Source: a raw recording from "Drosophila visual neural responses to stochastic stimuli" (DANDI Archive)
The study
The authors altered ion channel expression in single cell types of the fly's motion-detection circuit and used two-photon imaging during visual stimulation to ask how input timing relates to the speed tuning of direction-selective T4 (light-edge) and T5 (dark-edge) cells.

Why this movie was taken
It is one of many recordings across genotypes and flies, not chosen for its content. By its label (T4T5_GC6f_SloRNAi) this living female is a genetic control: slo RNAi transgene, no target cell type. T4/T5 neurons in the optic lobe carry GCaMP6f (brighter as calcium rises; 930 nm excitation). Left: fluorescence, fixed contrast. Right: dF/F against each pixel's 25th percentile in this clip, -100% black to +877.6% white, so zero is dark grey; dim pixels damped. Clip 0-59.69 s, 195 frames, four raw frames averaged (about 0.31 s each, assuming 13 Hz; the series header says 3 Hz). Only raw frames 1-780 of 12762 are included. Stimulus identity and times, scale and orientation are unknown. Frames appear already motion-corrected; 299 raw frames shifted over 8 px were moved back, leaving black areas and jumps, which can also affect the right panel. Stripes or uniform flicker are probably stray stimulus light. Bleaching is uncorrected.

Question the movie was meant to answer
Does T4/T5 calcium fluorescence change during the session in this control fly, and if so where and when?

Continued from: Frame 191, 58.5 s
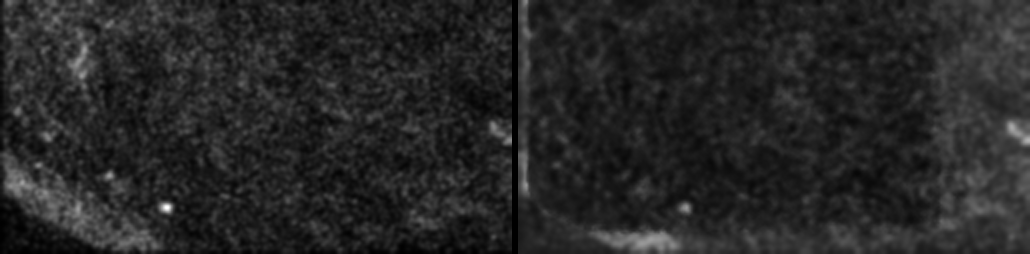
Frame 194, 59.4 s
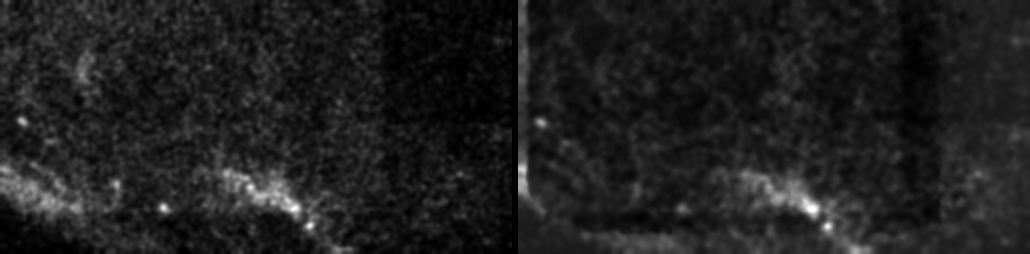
A sixth episode of T4/T5 activity begins, entering from the same side as the first and second sweeps. By 58.8 s a compact swelling lights up at the field edge beyond the puncta that lie along the band, and by 59.1 s it is an intense, elongated structure with a strand running into the neuropil. By 59.4 s a chain of swellings along that line, probably neighbouring axon terminals, is bright in raw fluorescence and dF/F, and the front has moved inward. Calcium entering successive terminals as an edge crosses adjacent receptive fields would produce this spread. The even background is rising, as it was before the first and third sweeps, so a bright edge is the likelier drive if that is stray light.

The third punctum keeps its place, and the first two of these frames carry no blank margin, so sideways drift and large corrections are poor explanations. Both nearby puncta are streaked at 58.8 s, so slight refocusing remains possible. The dimming at the field edge at 59.4 s is probably partial blanking, not calcium clearance.

This onset, about 13 s after the fifth, strengthens the case for a repeating drive. The short neurite of 58.5 s shows almost no dF/F rise, so it was probably not the start.

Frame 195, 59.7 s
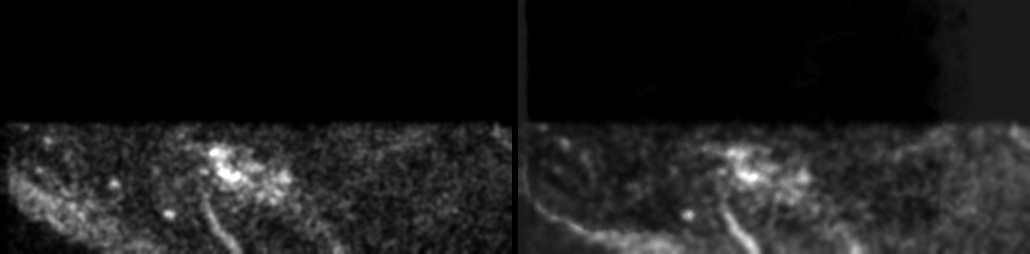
The sixth T4/T5 episode is still strengthening as the clip ends, with the strongest calcium signal passing inward along the chain of swellings. The terminals near the field edge fade, while those at the chain's inner end become an intense cluster in both raw fluorescence and dF/F. Terminals of neighbouring columns driven in turn by a moving edge would do this, the outer ones already clearing calcium.

A slender neurite between this cluster and the puncta also appears within one frame, probably an axon. The puncta move only slightly, so sideways drift cannot account for the advance. A very large correction blanks half the field, and a similar neurite beside swellings appeared with the large correction at 11.4 s, when activity was at the same stage of its sweep. Either the same axons respond again or the same tissue is brought into view.

With no decay recorded, this episode cannot be tested further. Across the minute, T4/T5 activity crosses the neuropil in repeated sweeps, two in one direction, then two reversed, then one in the original direction. Other control flies respond at similar times, so a visual stimulus is the probable cause.

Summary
T4 and T5 neurons compute motion direction by comparing differently delayed inputs from neighbouring points in space. In other work, each subtype prefers one cardinal direction and sends its axon to one lobula plate layer, and the optic lobe is retinotopic (PMC5582866). Here most labelled neuropil stayed near resting calcium, apart from one curved neurite that brightened at 0.6-1.5 s, until activity swept across it. After fine neurites appeared at 9.2 s, successive rows of swellings, probably axon terminals, lit up from the field edge beyond the lower punctum to the edge on the upper punctum's side (10.8-13.2 s). A second sweep ran the same way (23.4-25 s), a third ran in reverse (33.2-35.4 s), a fourth ran in reverse about halfway (45.5-46.8 s), and a fifth in the original direction was under way as the clip ended (from 58.8 s). Separate terminals at the upper-punctum edge lit at 21.2-24.6, 36.6-38.5 and, weakly, 41.8-42.2 s, and a neurite bundle at 48.6-49.5 s. Focus shifted lastingly between about 37 and 43 s.

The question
Yes. T4/T5 fluorescence changes in orderly sweeps through the neuropil, in raw fluorescence and dF/F; the frames at 11.4, 12.0, 12.6 and 13.2 s show one crossing, 33.8-35.1 s a reversed one, and 0.0 s the quiet state. Calcium is the best explanation. Measured from fixed puncta the front advances almost linearly, the lower punctum stays sharp through most of the first two sweeps, and dF/F at the 12.6 s site falls from about 790% to 370% in 0.6 s with the tissue aligned. The 37.5-38.8 s fade is weaker evidence, because focus was shifting. Large corrections accompany some sweeps but not the 45.5-46.8 s one. Four other control flies show bursts at similar times, so the drive is probably visual, although the stimulus is not recorded. Border dF/F is unreliable because blanking lowers its baseline. Subtype, tuning curves and any effect of genotype cannot be judged.

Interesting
1. The sweeps recur about 10-13 s apart, and responses in four other control flies follow a similar schedule (correlation 0.36-0.66 without any time shift). The steadiest of those recordings repeats the order: two sweeps one way, two reversed, then the first direction again. I am fairly confident that a shared stimulus sets this rhythm; its absolute period depends on the uncertain frame rate. Stimulus logs would settle it.

2. The even background is about 40% higher between the first and second sweeps, and again between the third and fourth, in this fly, and rises and falls at similar times in other controls. If this is stray light from the screen, bright edges drove sweeps one, three and five, and dark edges two and four, so T4 and T5 would alternate. Confidence is moderate. Imaging T4-only and T5-only driver lines with the same stimulus would test it.

3. Terminals at the upper-punctum edge respond before or after sweeps rather than within them. They could belong to a subtype in another layer driven by another part of the stimulus, or come into view as focus shifts. Confidence is low. Imaging several planes with a calcium-insensitive red marker and edges in four directions would separate these.

